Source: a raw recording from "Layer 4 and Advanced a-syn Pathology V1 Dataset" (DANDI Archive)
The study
Alpha-synuclein preformed fibrils, which seed Lewy-like aggregates, were injected into mouse primary visual cortex (V1). Neuronal calcium was then imaged in vivo, in layer 4 at 3-6 months and in another mouse line at an advanced stage. The files do not say whether this mouse got fibrils or was a control.

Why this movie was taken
One of many runs collected to follow V1 activity after injection; nobody chose it for what it shows, so it may be uneventful. Live Scnn1a-Cre:GCaMP8s mouse, 3 months after injection, two-photon imaging. GCaMP8s, mainly in layer 4 excitatory neurons, brightens when they fire; it does not label aggregates. The run is labelled DG, read as drifting gratings; stimulus times are not stored. Left: fluorescence, fixed contrast. Right: same field, dF/F above each pixel's 30th percentile in this clip, black 0% to white +76%; fine speckle is noise, embossed edges are tissue motion. Raw frames 81-680 of 1500 at 10 Hz, 4 averaged per frame (0.4 s), 150 frames, 0-59.6 s from clip start. Frames rigidly aligned (largest shift 4 px), smoothed and downsized; bleaching uncorrected. Scale not recorded; orientation uncertain.

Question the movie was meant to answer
Which cells, if any, change in fluorescence during this visual stimulation run, when, and are changes shared or separate?

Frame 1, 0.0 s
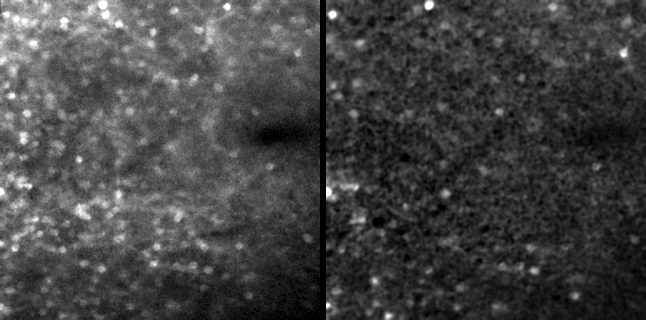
Excitatory neurons of layer 4 in mouse V1, the main cortical target of visual thalamic input, carry GCaMP8s here. When thalamic drive and recurrent excitation make them spike, calcium enters through voltage-gated channels, binds the sensor and brightens the soma for a fraction of a second or longer. Many layer 4 cells prefer particular orientations, so drifting gratings should recruit different subsets in turn. Alpha-synuclein aggregates could disturb this by damaging synapses or altering excitability, but this mouse's treatment is unknown and aggregates are unlabelled.

The population is sparsely active at this moment. Many small round somata are visible in diffuse neuropil, yet only a scattered minority stand clearly above their own baselines in dF/F, and neighbours differ. Bright somata in raw fluorescence are not necessarily firing, since expression and resting calcium also set brightness. A few soma-sized spots sit at or below baseline, probably cells that are more active later in the clip. The neuropil is slightly raised fairly evenly, which could be weak shared input or simply less bleaching at the start. The elongated dark zone is probably a blood vessel's shadow. A bright streak near one edge may be tissue motion. Whether a grating is on cannot be told.

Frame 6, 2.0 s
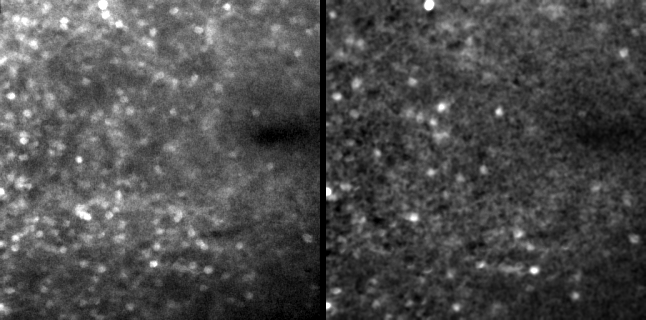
Layer 4 becomes broadly more active, and within this rise a local group of neurons joins at slightly different times. Left of centre, one soma lifts above baseline by about 0.8 s and grows stronger, and several close neighbours join by 1.2-2.0 s. Shared thalamic or recurrent input could recruit such a patch, as nearby V1 cells view overlapping parts of visual space. Activity is not confined to it: neurons standing clearly above their surroundings rise from about 25 to 40 by 1.2 s, scattered over the field, and one near the bottom strengthens at 1.6 s. Most somata still stay quiet.

Other neurons follow their own courses. One near the left side flares at about 0.4 s and has lost more than half of its extra signal within a second, while a cell at the top edge stays bright, probably through repeated spiking because GCaMP8s would otherwise decay. The neuropil also rises by 0.8 s and partly subsides by 2.0 s, suggesting a brief, broader increase in axonal and dendritic activity. That rise weakens my earlier bleaching explanation, since bleaching only dims. A grating onset or an arousal change could both produce it.

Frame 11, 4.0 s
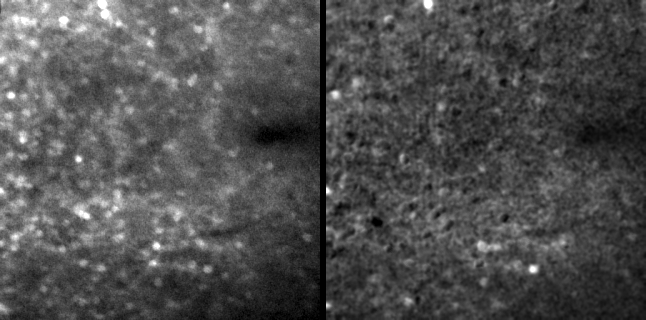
The active population thins out quickly, each neuron on its own schedule. Neurons standing clearly above their surroundings fall from nearly 40 at 2.0 s to about ten at 4.0 s. The local group's brightest soma and a separate cell to its right hold until about 2.8 s, then lose much of their signal by 3.6 s. A neuron below them falls more gradually. Smooth dimming over a second or so suggests that spiking slowed or stopped while calcium was pumped out and released GCaMP8s; declining input or local inhibition could cause this. The top-edge neuron and one near the bottom stay bright, so silencing is selective.

The neuropil drops across the field by 3.2-3.6 s, consistent with weaker shared activity. Its rebound at 4.0 s comes with embossed edges and new dark soma-sized spots, so tissue motion makes it doubtful. A soma in the lower field brightens at 3.6 s, from +20% to +42%, and may be newly recruited, but the row of raised signal beside it could be movement.

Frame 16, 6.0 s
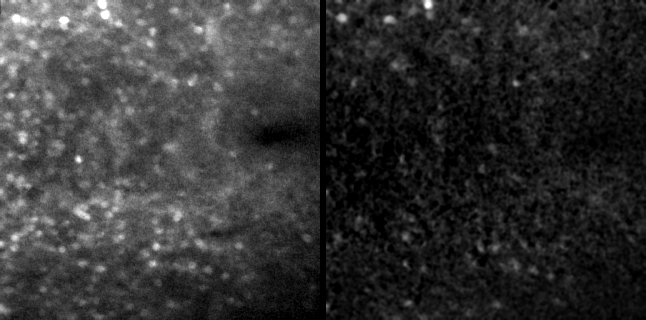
Layer 4 settles into a quieter state while a few neurons near the top keep firing or join in. The neuropil falls to near baseline by 4.8 s and stays there through 6.0 s, so shared axonal and dendritic activity has probably dropped, perhaps between stimuli or as arousal fell. Somata stay sharp, so a lasting focus shift is unlikely.

The lower-field neuron peaks around 4.0-4.4 s, then dims over about a second, as expected when spiking stops and calcium is cleared. The near-bottom neuron that had outlasted the earlier silencing also fades now, from 87% above its low level at 4.4 s to 27% at 6.0 s. The row of raised signal beside the lower-field neuron fades gradually over a similar period, which makes real co-activity of those neighbours more plausible than I suggested, though smearing at 4.8 s shows that motion still contributes.

The top-edge neuron stays bright, so its drive or excitability is not tied to the field-wide decline. To its left, one soma rises from about 4.4 s and another by 5.6 s, and both remain raised. Their staggered onsets point to separate recruitment.

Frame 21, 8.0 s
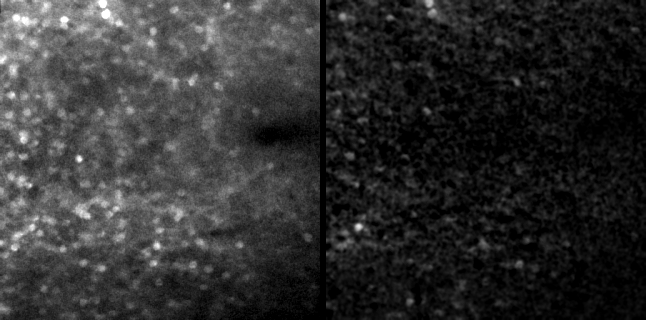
Layer 4 stays sparsely active, and the few firing neurons hand over to others rather than rising together. Of the two neurons left of the top-edge cell, the nearer one dims from about 6.0 s and is weak by 7.2 s, while the farther one loses only part of its signal and is still moderately raised at 8.0 s. Bouts here last only a few seconds, and calcium is probably being cleared as spiking slows. The top-edge neuron holds until 6.8 s, then drops to roughly half and partly recovers by 7.6 s. That drop coincides with embossed tissue edges at 7.2 s and the cell sits at the image border, so movement may account for part of it.

In the lower left, one neuron brightens at 7.6 s and more strongly at 8.0 s, the clearest new recruitment here. Slight elevation in cells beside it could be weak shared input. Another neuron nearby is briefly raised around 6.8-7.2 s and is gone by 7.6 s.

Faint neuropil signal shifts from the right side toward the left by 7.6 s. This might be regional input moving, but a small tilt or focus change is equally plausible. Nothing resembles a field-wide stimulus response.

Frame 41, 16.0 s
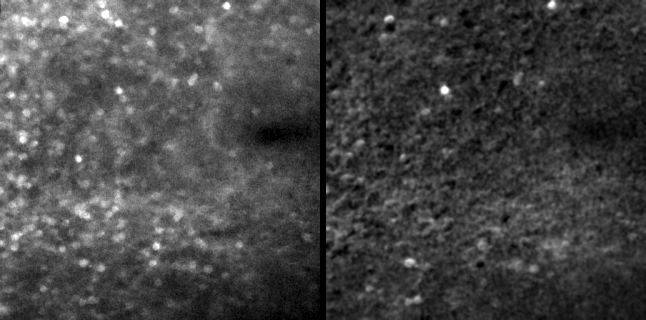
Layer 4 swings between quiet and more active states, with a different set of neurons joining each rise. Shared signal falls in single steps at 8.4 and 12.4 s, stays low for about a second, and returns at 10.0-10.4 and 13.6 s. Somata stay sharp at the low points, and bright tissue gains more than dim tissue, so defocus or uniform stray screen light is a weak explanation. Shared synaptic activity, paced by gratings or arousal, is probable; two falls 4 s apart hint at a cycle but cannot establish one.

The lower-left neuron is nearly silent by 9.6 s. At 10.4 s one neuron in the lower field and another at the right edge flare, then fade by about 12 s; only the right-edge cell returns strongly, at 13.6 s. In that same step a neuron left of centre switches on abruptly, to about 50% above its low level and above 80% by 14.0 s, and it stays bright. A top-edge neuron, different from the one active at the start, joins at 14.4 s, and several scattered upper-field neurons fire too. By 16.0 s most have dimmed, while these two persist, suggesting cell-specific drive within shared input. Embossing at 16.0 s makes weaker changes unreliable.

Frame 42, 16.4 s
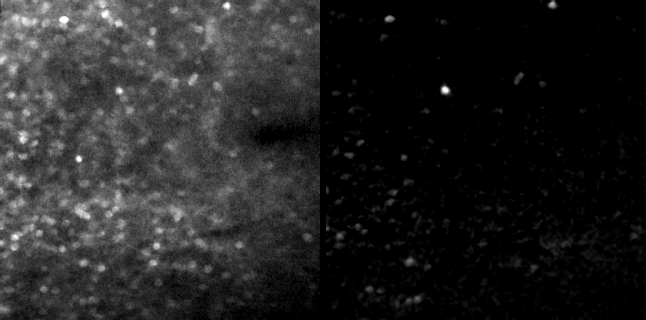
Layer 4's shared activity collapses within one 0.4 s step, while a few neurons stay active. Fluorescence across the field falls by about a fifth, leaving the neuropil at or below baseline nearly everywhere except a faint patch in the lower right, and most raised somata sink with it. GCaMP8s can decay in a few hundred milliseconds, so a sudden loss of synchronous input, perhaps with local inhibition, could produce this. The tissue embossing at 16.0 s disappears in the same step, but the neuropil was already raised at 15.6 s without it and somata stay sharp, so motion or focus explains little of the drop. Similar one-step falls came at 8.4 and 12.4 s. The 4 s spacing is what a repeating grating cycle would give, though whether a grating ended is unknown.

The neuron left of centre and the second top-edge neuron remain strong, so their drive or residual calcium outlasts the shared signal. In the upper left, a soma that had a dark motion edge beside it is still raised without that edge, supporting real firing. The lower-left bright cell dims sharply, probably as spiking stops, though loss of the shared background contributes.

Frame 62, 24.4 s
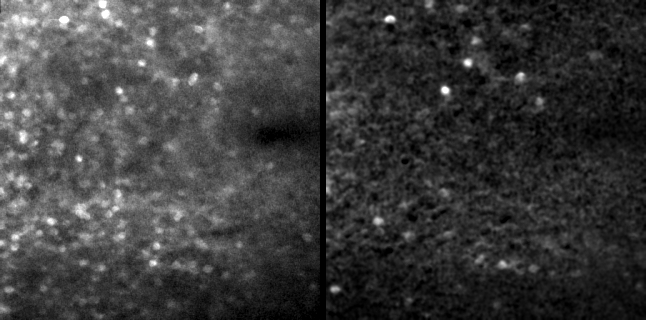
One layer 4 neuron keeps firing while others take short turns around it. The neuron left of centre stays 65-109% above its own low level throughout these 8 s, too long for residual calcium alone, so repeated spiking at a varying rate is likely. It ignores the shared lows near 17 and 20.4-21.2 s. Intrinsic excitability or lasting input could sustain it, but this does not identify pathology.

From about 18 s several lower-left neurons and one lower-field neuron flare, peak near 18.8 s, and have largely faded by 20.4 s as the neuropil falls to baseline, consistent with a brief input that ends. That fall comes 4 s after the collapse at 16.4 s, continuing the earlier spacing. The neuropil is raised again at 21.6 s, when another lower-field neuron flares. A corner cell peaks at 22.8 s, and several upper-field cells are strong from 22.4-22.8 s onward, among them the original top-edge neuron; the upper-left one returns at 24.4 s. So the broader rise again accompanies staggered recruitment, not a uniform response.

The second top-edge neuron, still raised at 20.0 s, drops with the shared signal at 20.4 s.

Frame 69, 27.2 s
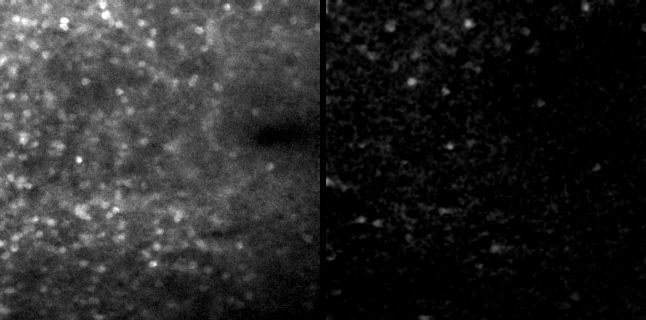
The layer 4 neuron left of centre that fired for so long finally quiets, as a nearby neuron becomes active. It stays strong through 26.0 s, drops by almost half at 26.4 s and is faint at 27.2 s, so spiking has probably slowed while calcium is cleared. The neighbour rises at 25.6 s, overlapping the last half second of strong signal, and persists even as shared signal falls. Different tuning or competition through local inhibition could explain the exchange, but the overlap and a single pair cannot show that one suppresses the other.

Elsewhere, the lower-left neuron peaks around 24.8-25.2 s and dims gradually, the bright upper-left neuron also fades, and a top-field neuron joins from 25.6-26.4 s and remains.

The neuropil drops abruptly at 24.8 s, about 4 s after the previous fall, while these somata stay bright. It partly recovers and is low again at 27.2 s. This again separates shared input from individual firing. The small rise at 26.8 s comes with strong embossing, so it may be largely movement and is poor evidence for a stimulus response.

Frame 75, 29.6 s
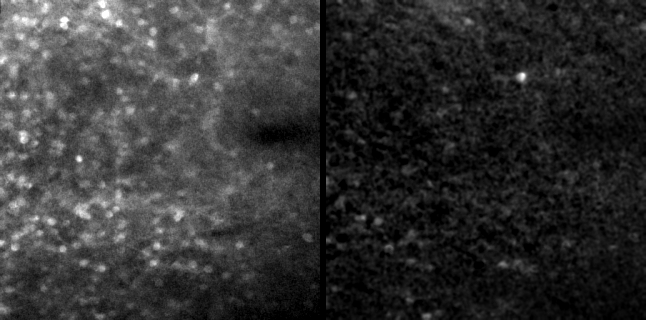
Layer 4 sinks into its most complete lull so far, then shared activity returns abruptly. From 27.6 to 28.4 s the neuropil and nearly all raised somata fade. The neuron that took over left of centre and the top-field neuron dim too, and by 28.8 s almost nothing stands above baseline. Somata remain sharp in raw fluorescence, so loss of focus is an unlikely main cause. Withdrawn thalamic or recurrent drive is more probable, although black here means at or below each pixel's low reference level, not zero spiking.

Between 29.2 and 29.6 s fluorescence across the field jumps by over a fifth, consistent with synchronous input. One upper-field neuron right of centre, which had also fired at 24.4 s, flares in the same step to about 60% above its low level, so it probably fired a burst. A few lower-field cells rise weakly. This return comes 8 s after the one at 21.6 s and 16 s after the one at 13.6 s, whole multiples of the 4 s spacing, which favours a timed stimulus somewhat over arousal or spontaneous network activation. Some motion may add to the rise.

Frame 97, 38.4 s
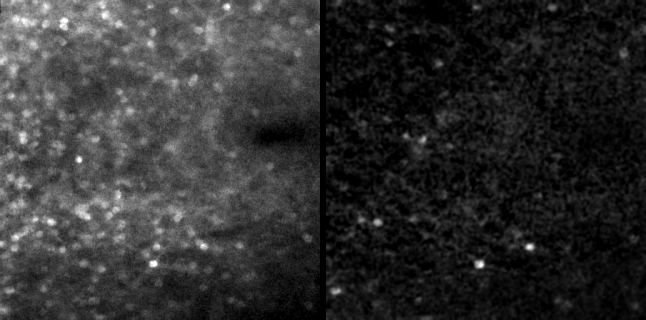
Layer 4 keeps alternating between near-silence and shared activity, and individual neurons can fire in either state. The burst at 29.6 s is gone by 31.2 s. The neuropil rises again at 31.6-32.0 s, then collapses in one step at 32.4 s, when almost nothing is raised although faint crescent-shaped edges show some movement. By 33.6-34.0 s it is up across the field, and neurons beside the vessel, in the lower field and at the right edge are active. This fits returning synaptic drive.

The vessel-side neuron fades by 35.2 s while the right-edge one strengthens and one left of centre fires. Shared signal collapses again at 36.4 s. In that low state the lower-left neuron from 24.8 s switches on and is strong by 36.8 s while somata remain sharp, so its firing does not need a detectable population-wide rise.

At 38.4 s the neuropil partly recovers. The lower-field neuron from 34.0 s fires again beside the one that flared at 21.6 s, which has been active since 37.6 s, suggesting recurring but cell-specific recruitment. The abrupt falls at 12.4, 16.4, 20.4, 32.4 and 36.4 s all fit a 4 s cycle. Gratings shown at that interval would explain it better than arousal, but stimulus times are missing.

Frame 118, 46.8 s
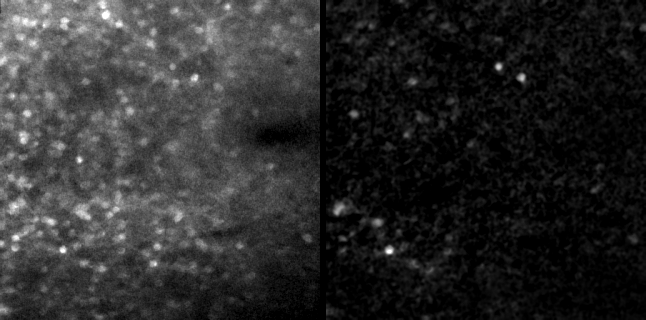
Layer 4 passes through another deep lull and recovery, with firing again handed between small sets of neurons. The two strong lower-field neurons are back near baseline by 40.0 s, so their bout was brief. The lower-left neuron that began firing alone at 36.4 s lasts far longer, staying raised until 42.0 s through both low and raised neuropil. One top-field neuron is strongly raised from about 39 to 43 s and still visible at 44.0 s, when the neuropil is at or below baseline almost everywhere, then fades. Its firing or residual calcium therefore outlasts the shared signal.

The decline to the lowest point, at 44.8 s, is uneven: the lower right is already dark at 42.4 s while the upper field stays raised. Regional loss of synaptic input could do this, but a slight tilt or focus change could too.

As neuropil returns at 45.6 s, a left-side neuron flares and the long-active lower-left neuron fires again, more weakly. An upper-field pair right of centre brightens at 46.4 s, one of them the neuron that burst at 29.6 s, and stays bright at 46.8 s as neuropil falls. Another lower-left neuron joins then, also in raw fluorescence. The pair may share drive, but no stimulus link can be shown.

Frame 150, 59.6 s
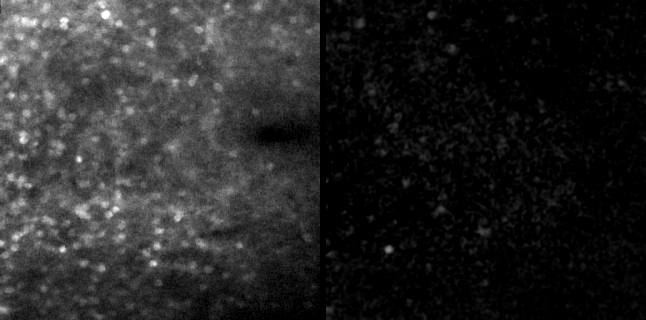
Layer 4 drops into a lull about as deep as the one at 44.8 s but longer, recovers, and ends with a neuron from earlier bouts firing again. Before it, from 48.8 to 50.8 s, several lower-left neurons fire: the long-active one, one near the left edge, and briefly at 50.0 s the one seen at 46.8 s, while the corner cell from 22.8 s peaks at 50.8 s. The upper-field pair had quieted by 48 s. From 52.4 to 52.8 s virtually the whole field is at or below baseline while somata stay sharp, so withdrawn synaptic drive is more plausible than lost focus.

By 53.6 s the neuropil rises again. The lower-field neuron that fired at 34.0 and 38.4 s flares to about 100% above its low level at 54.0 s, stays strong through 56.4 s and is nearly gone by 57.6 s, suggesting a short bout of spiking followed by calcium clearance. A cell below the vessel outlasts it slightly.

The lower-left neuron seen at 46.8 and 50.0 s flares at 58.4 s, then dims by 59.6 s. Each time the neuropil around it was raised by about 10%, yet many neighbours stayed quiet, so it probably has selective drive within fluctuating shared input. Tuning to gratings could explain this, but without stimulus times neither tuning nor pathology can be inferred.

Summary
Layer 4 excitatory neurons in V1 receive visual thalamic input and excite one another. Their spikes admit calcium, which brightens GCaMP8s. Activity was broadest in the first 3 s, with up to about 40 neurons clearly raised, then sparse, with small sets of neurons taking turns within a fluctuating shared neuropil signal. A local group left of centre joined from about 0.8 s and was mostly quiet by 4 s. The top-edge neuron stayed bright until 6.8 s, as the neuropil fell toward baseline, and returned at 22.4-26 s. One neuron left of centre switched on at 13.6 s, as shared signal returned, and stayed bright until about 26 s. It outlasted the neuropil collapse at 16.4 s, so repeated spiking is likely. After a lull at 28.8 s, one upper-field neuron flared with returning neuropil at 29.6 s. Deep lulls recurred at 44.8 and 52.4 s, each followed by recovery with different active cells. The shared falls and returns kept to a rhythm of about 4 s. A lower-left neuron active at 46.8 and 50.0 s fired again at 58.4 s and was dimming at 59.6 s.

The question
The movie answers this largely. It shows which neurons change and when: the top-edge cell (0-6.8 s), the left-of-centre cell (13.6-26 s), the upper-field cell (29.6 s), a lower-left cell (36.4-42 s), a lower-field cell (54.0-56.4 s) and a recurring lower-left cell (46.8, 50.0 and 58.4 s) are the clearest. Changes are both shared and separate. Neuropil rises and falls broadly, and most bouts begin about 1.2-2.8 s after each 4 s mark of the clip, yet which cells join differs each time and a few ignore the rhythm, as at 16.4 s, when one neuron stays strong over dark neuropil. Motion makes some smaller changes uncertain. The rhythm is probably set by the gratings, but stimulus times are missing, so this is inference; nothing shows whether fibrils altered activity.

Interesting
1. One neuron stayed bright for about 12-13 s through shared falls at 16.4, 20.4 and 24.8 s. This could be lasting input, high intrinsic excitability or unusual calcium handling. I am confident of the duration, but not the cause; if each grating lasts one 4 s cycle, tuning to a single grating is unlikely. Repeated stimulus-timed runs, then targeted electrical recording, would separate these; staining for phosphorylated alpha-synuclein could test a link to aggregates.

2. The shared signal falls abruptly at 12.4, 16.4, 20.4, 32.4 and 36.4 s and often returns at 13.6, 21.6, 29.6, 33.6 and 53.6 s, a 4 s cycle with some beats weak or missed. Grating runs from two other mice in this dataset show the same period, whereas one spontaneous run and two other grating runs of this mouse do not, so stimulus pacing that varies with state or run is my favoured reading. Neuropil in V1 layer 2/3 also follows gratings more reliably than somata do (PMC5519560). Somata stay sharp at the lows and the change scales with local brightness, against defocus or stray screen light; a calcium-insensitive second fluorophore, pupil and running records and stimulus times would settle it.

3. Some neurons fire again in separate bouts, and the lower-left one of 36.4-42 s did so in both low and raised neuropil. Orientation tuning or spontaneous firing could explain this. I am fairly sure of recurrence but unsure of tuning; repeated, randomised orientations and blank trials would test it.

